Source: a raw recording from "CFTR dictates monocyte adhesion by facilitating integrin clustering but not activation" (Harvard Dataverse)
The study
The authors ask what role CFTR, the chloride channel mutated in cystic fibrosis, has in monocyte adhesion. Monocytes are recorded in a flow chamber on three experiment days, with or without the chemokine CCL2 and with 0, 10 or 50 µM CFTR inhibitor.

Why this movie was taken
It is one of many fields from the adhesion assay (15 September 2022), here with CCL2 and 50 µM inhibitor (compound and timing not recorded). 'Adherence' in the file name is the assay, not a description of each cell. The paper describes a chamber coated with P-selectin and ICAM-1. The monocytes' source is not recorded for this assay; other folders use human blood monocytes. Single panel, transmitted light with DIC-like relief, no fluorescence; integrins are not labelled. Dark bands at top or bottom appear to be channel walls. Flow runs right to left (inferred from motion); shear stress and time since perfusion began are unknown. No addition is recorded during the movie. 512 x 512 px, about 0.97 µm per pixel (inferred); 30 raw frames, 0.1 s apart (inferred), 0 to 2.9 s, fixed contrast, no registration or shading correction. Cell density differs between fields.

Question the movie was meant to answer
Under flow, with CCL2 and CFTR inhibitor, which monocytes move, which stay in place, and how far do they travel in about 3 s?

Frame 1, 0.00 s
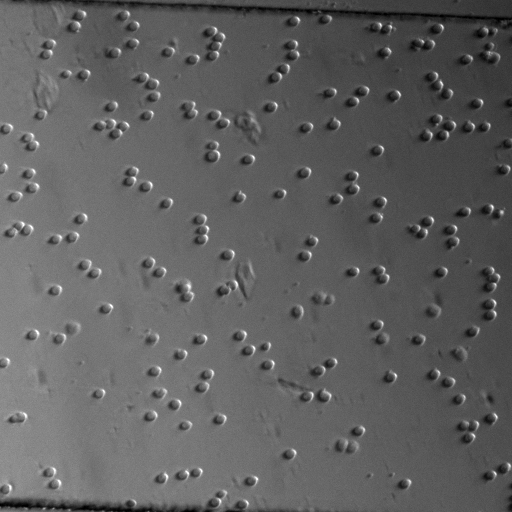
Monocytes are captured from flow in two steps. PSGL-1 on their microvilli forms short-lived bonds with P-selectin, letting cells tether and roll. In other work, CCL2 acting through CCR2 then triggers Gi signalling that activates β2 integrins such as LFA-1 and gathers them into clusters, so they grip ICAM-1 and the cell arrests. CFTR is linked to this step, but how is disputed: one study of cystic fibrosis monocytes found defective integrin activation (reviewed in PMC8699441), while later work found normal activation with failed clustering (described in PMC13685610). Either way, blocking the channel should leave more cells rolling or slipping and fewer held fast. The movie tests this by showing which cells resist the flow for about 3 s.

At the start, well over a hundred monocytes lie across the channel floor, alone or in short chains and small clumps. Nearly all are compact and round, about 10 µm wide, so few have begun the spreading that can follow firm arrest. Some carry a small bump or tag, perhaps a membrane protrusion or attached debris. A few wider, paler cells have low relief but outlines nearly as crisp as the others, so they are probably flattened or altered cells at the surface, not cells floating above it. The few large, textured bodies may be spread cells or residue. Clumping could reflect capture beside already bound cells, or aggregates delivered by the flow. A single frame cannot separate rolling from arrest, and integrin state is not visible.

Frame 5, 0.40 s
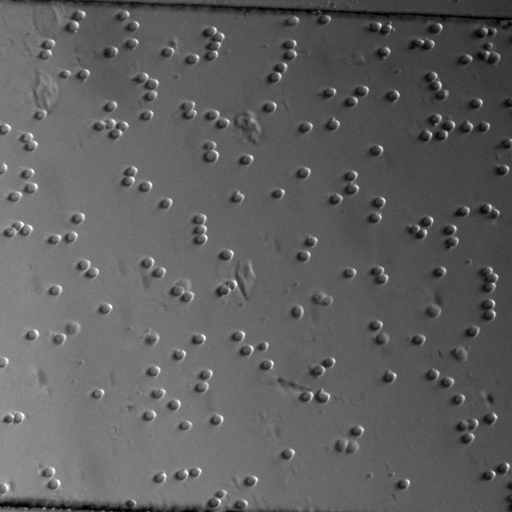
Most monocytes are creeping downstream, which fits slow rolling on P-selectin: bonds break at a cell's upstream edge as new ones form downstream. Over 0.4 s, most shift about 0.5 to 2 µm, with a median near 0.8 µm, while the debris and large textured bodies stay put, so this is cell movement and not stage drift. At about 2 µm/s, they are braked by adhesion rather than carried freely.

Speeds differ, probably because bond numbers do. A few cells go 3 to 6 µm, including one that slides clear of the pale cell it overlapped, and the upstream member of a three-cell chain, which advances almost 5 µm while its neighbours creep. Others do not measurably move and may be arrested or pausing between steps. No cell clearly washes away. Creeping fits weak integrin engagement under CFTR block, but one field without its control cannot show that.

Several wide, pale cells hold still, so they are probably attached firmly, as flattened cells would be.

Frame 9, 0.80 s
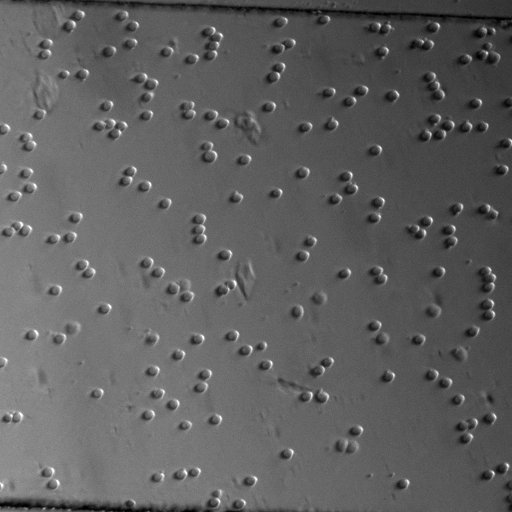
Rolling on short-lived bonds is turning out to be jerky. Over this interval most monocytes still creep about 0.5 to 2 µm, but two near the upper wall jump about 11 µm and then brake. Both let go between 0.4 and 0.5 s, one covering nearly all its distance in that 0.1 s, the other leaving its chain and stopping beside the cell next to it. The remaining cells keep their pace, so this was not a general surge in flow. The last bonds at each cell's upstream edge probably failed together, leaving it loose until new P-selectin bonds caught it. Another monocyte blurs briefly, slips about 6 µm, then sharpens and slows; its pointed downstream tail is replaced by a tag on its flank, so it probably pivoted or rolled over.

Capture sometimes fails: the smaller of the two paired pale cells, which had been edging forward beside its motionless partner, vanishes between 0.6 and 0.7 s. A faint trail about 130 µm long runs downstream from it at 0.7 s, as expected if flow swept it away. Probably unattached cells also cross as faint streaks covering hundreds of micrometres within a frame, over a thousand times faster than the creep.

Several compact monocytes do not measurably move, which fits arrest, though 0.8 s cannot exclude a long pause. Slips followed by recapture suggest selectin-dominated adhesion, but do not show what CFTR block contributes.

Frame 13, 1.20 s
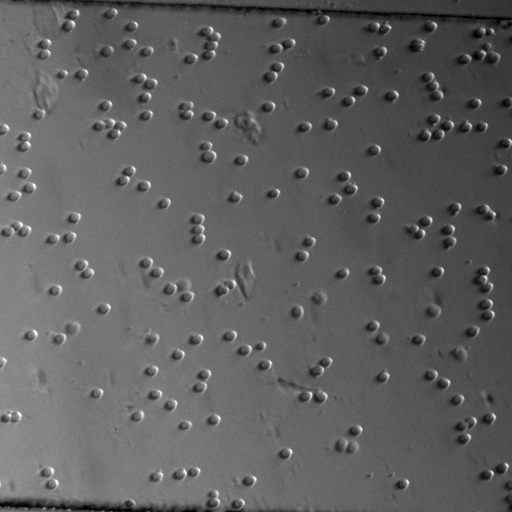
Rolling continues as slow creep broken by slip and recapture, so short-lived P-selectin bonds probably still carry much of the load. Most monocytes again move about 0.5 to 2 µm, but one near the upper wall leaves the debris beside it, travels about 18 µm within 0.1 s, then returns to creeping. For that moment it was almost unbraked, and new bonds caught it quickly. Another beside that wall slips about 10 µm, staying blurred for two frames, then sharpens. At 1.1 s four monocytes in widely separated parts of the channel slip at once, one in the lower half going about 7 µm in 0.1 s and 10 µm over the interval. The rest keep their usual 0.2 µm per 0.1 s, which argues against a surge in flow. Abrupt forward jumps of this kind follow the breaking of single load-bearing tethers in rolling neutrophils (PMC4928115), and something similar may act here.

Neighbours do not firmly hold each other. One monocyte in an upstream chain slides about 8 µm past its neighbours. In a close pair, the upstream cell seems to ride onto the other, leaving one textured outline, though losing a cell is possible.

The remaining pale cells stay put, strengthening the case that they are attached. Whether integrins help stop the slips, or CFTR block makes them commoner, remains unresolved.

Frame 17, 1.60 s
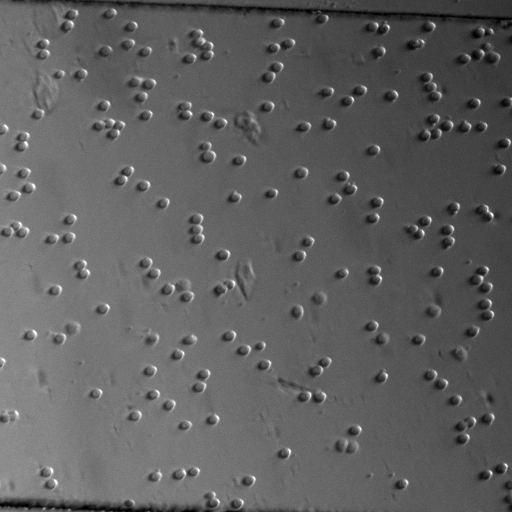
Most monocytes keep up the slow rolling of about 0.5 to 2 µm, but neighbours can also let go together. The two uppermost cells of the chain near the upper wall only creep until 1.4 s, appear smeared in mid-slip at 1.5 s, then sharpen again at 1.6 s, about 10 and 15 µm from where they began. The upstream one goes farther, so it probably lost its bonds and pushed or dragged its partner loose. Fresh P-selectin bonds then probably caught both, while the rest of the chain mostly crept. So, although contact does not anchor neighbours, it may spread a slip between them.

Elsewhere, single monocytes move about 4 to 7 µm. One in the lower half does so as a steady glide of about 2 µm per 0.1 s from 1.3 s onward, so loosened bonds do not always fail in one step.

The textured pair from the last note again shows two overlapping bodies, so a lost cell is now unlikely. The pale cells stay attached, and I see no washout. At 1.6 s a probably unattached cell crosses almost the whole field as a streak, a measure of how strongly the others are braked. Quick recapture shows adhesion remains effective, but not whether CFTR block has weakened integrin arrest.

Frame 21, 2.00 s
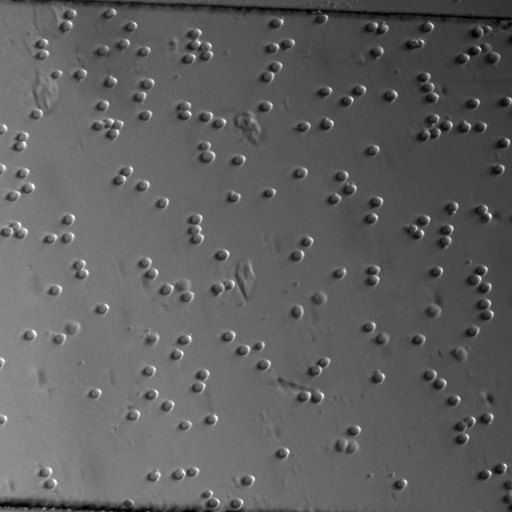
Slow rolling persists, and the largest release so far again ends in recapture. In a three-cell group below the upper wall, the downstream monocyte creeps less than 2 µm until 1.7 s, then jumps about 20 µm in 0.1 s. It is faint at 1.8 s, as expected if it was still arriving during that exposure, sharp again by 1.9 s, and moves only about 2 µm more. Its last bonds probably failed before it met P-selectin again; whether it also lifted from the surface cannot be seen.

Its two neighbours only creep, so a departing downstream cell need not pull others loose. That slightly favours pushing over dragging in the earlier paired slip.

Another monocyte, still gliding at 1.6 s, advances about 2.5 µm in the next 0.1 s and then slows to ordinary creep, consistent with new bonds forming. At the downstream edge, one of two touching cells leaves view between 1.6 and 1.7 s, so whether it detached or was recaptured is unknown.

Most monocytes creep about 0.5 to 2 µm, and the pale cells hold. CFTR's contribution remains unresolved.

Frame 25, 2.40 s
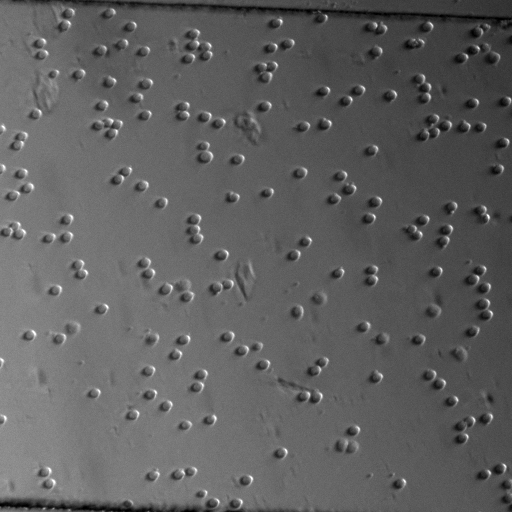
Capture from flow is now visible, with its approach. A free monocyte enters at the upstream edge by 2.0 s as a faint streak, bends around the uppermost cell of a three-cell chain at 2.1 s, and runs on about 120 µm in 0.1 s, roughly 1 mm/s. At 2.20 s it appears, slightly blurred, on the downstream side of a pair below the upper wall. By 2.30 s it is sharp and creeping at only about 0.5 µm per 0.1 s. This supports the idea that some clusters grow by capture beside bound cells. Known routes are L-selectin on an arriving cell binding PSGL-1 on an attached one, or tethering to the coating in its slowed wake; these frames cannot separate them.

The passing cell seems to jostle those it meets. The chain's uppermost cell shifts about 2 µm as the streak bends around it and about 5 µm over the interval, and the pair's upper cell shifts about 3 µm as the newcomer arrives. The chain's lowest cell slips almost 4 µm between 2.20 and 2.30 s, about 7 µm in all, while the middle one creeps. Most other monocytes keep rolling slowly. The newcomer shows that initial capture still works in this condition, but integrin arrest needs longer observation and an untreated control.

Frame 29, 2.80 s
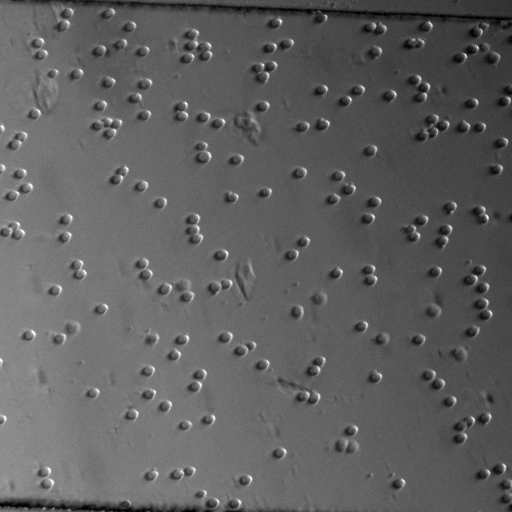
Adhesion now fails for a sharp, surface-level monocyte. Near the downstream edge, one of two side-by-side cells creeps about 2 µm between 2.4 and 2.7 s, several times faster than it had earlier, then is gone at 2.8 s, while its upstream neighbour keeps creeping. Only a faint smear and a weak trail toward the downstream edge remain, and by 2.9 s nothing is left, so its last bonds probably broke and flow swept it out of view. Its quickening creep suggests bonds were being lost before the final release, so this was a failing roller and not an arrested cell coming loose.

Other monocytes keep slipping and braking. In a three-cell chain upstream, the uppermost and lowest cells each advance almost 4 µm over the same period, while the middle one moves about 1 µm, so each probably depends on its own bonds. Elsewhere a monocyte moves about 5 µm, most of it in the first 0.1 s, and slows against its downstream neighbour, one way clusters can form by rolling. Another enters at the upstream edge. The pale cells hold.

Most cells are still slowly rolling, but CFTR's contribution needs the untreated fields.

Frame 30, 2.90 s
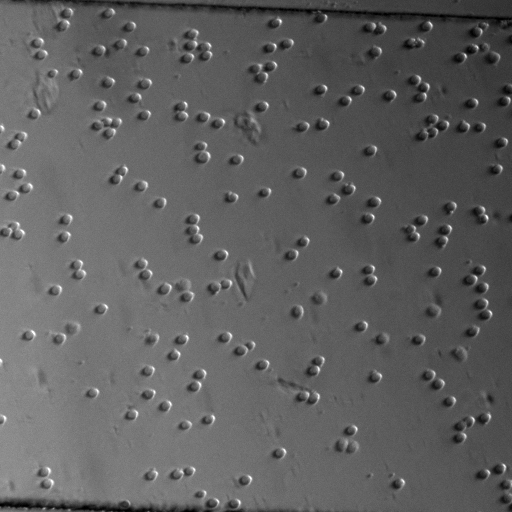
Adhesion holds through the last 0.1 s. Most monocytes move about 0.5 µm or less, no further cell is clearly lost or gained, and the pale cells stay attached. The main exception is the downstream member of the three-cell group below the upper wall, the newcomer captured at 2.20 s. It slips about 2 µm while its two neighbours creep 1 µm or less. It had never stopped completely, so it is probably held by a few P-selectin bonds and not by firm arrest.

Over the 2.9 s, slow creep, brief pauses, slips with recapture, one new capture and a few losses coexist. Cells that stayed still form a separate group: they shifted less than 0.5 µm in total, whereas the slowest of the tracked moving cells went about 2 µm, so few rollers are being mistaken for arrested cells. The mix fits P-selectin braking with incomplete integrin arrest, as CFTR block would predict. However, monocytes in same-day fields without CCL2 or inhibitor also creep at similar speeds, so the creep itself does not require the block. "Rolling" is inferred mainly from displacement, because only a few tagged cells show any turning. Attributing the slips to CFTR requires comparing displacements with CCL2-treated fields lacking inhibitor, at matched shear and time since perfusion began.

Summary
Under flow, monocytes roll on brief PSGL-1 bonds with P-selectin. In other work, CCL2 signalling then activates and clusters β2 integrins, which grip ICAM-1 and stop the cell; CFTR is reported to support this step, in later work through clustering and not activation (PMC13685610). Here most of the well over a hundred cells stayed compact and crept downstream from 0 to 2.9 s, usually about 0.5 to 2 µm per 0.4 s. This probably reflects bonds breaking upstream and reforming downstream. Creep was broken by slips: two 11 µm jumps at 0.4 to 0.5 s, an 18 µm jump at 0.9 to 1.0 s, a paired slip from 1.4 to 1.6 s, and a 20 µm jump at 1.7 to 1.8 s. Each ended in renewed braking. One pale cell was swept away at 0.6 to 0.7 s. A newcomer moving at roughly 1 mm/s skirted one rolling cell and was captured beside a pair at 2.2 s. A sharp cell disappeared at 2.8 s; it had crept about 8 µm since the start, faster toward the end, so it was not arrested. Integrin state was never visible, and only a few tagged cells showed any turning.

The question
Partly. Comparing 0.00 with 2.90 s, about nine in ten monocytes move: their median net travel is about 8 µm, half lie between about 5 and 12 µm, about a dozen exceed 16 µm, and one near the upper wall travels 33 µm. About 17 stay within 0.5 µm: nine compact cells and eight pale, wide ones. Among tracked cells none travels between 0.5 and 2 µm, so the still cells are a distinct group for these 3 s. The 0.80, 1.60 and 2.40 s frames show that travel combines steady creep with sudden slips. The movie therefore answers who moves and how far, but not whether still cells are integrin-arrested or whether CFTR inhibition causes the movement. Rolling cells creep at similar speeds in same-day fields without CCL2 or inhibitor, and the still fraction differs widely between fields of this same condition. A verdict needs several matched CCL2 fields without inhibitor.

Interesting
1. Sixteen of the roughly 17 still monocytes lie in the lower half of the channel, while the largest slips lie near the upper wall. The coating, local shear or cell residence time may differ across the channel. The pattern is clear here, but its cause is uncertain. Map displacement across many fields, image labelled P-selectin and ICAM-1, and measure flow with beads.

2. Slipping cells are often caught again within 0.1 to 0.2 s. Long tethers or dense selectin might keep released cells near the surface; in rolling neutrophils, breaking one tether produces an abrupt forward jump (PMC4928115). Recapture is well supported; the mechanism is a guess, and the brief blur of slipping cells can come from motion within one exposure. Use faster imaging, labelled membranes, and P-selectin dilution or PSGL-1 blockade.

3. Many pairs and chains lie across or oblique to the flow, whereas secondary capture in other systems often builds strings along it. Rolling cells may catch up and deflect around neighbours, as the newcomer did before its capture, or cells may arrive clumped. I am moderately sure of the orientation and unsure of its origin. Record from the start of perfusion, measure pair angles against random placement, and block L-selectin.

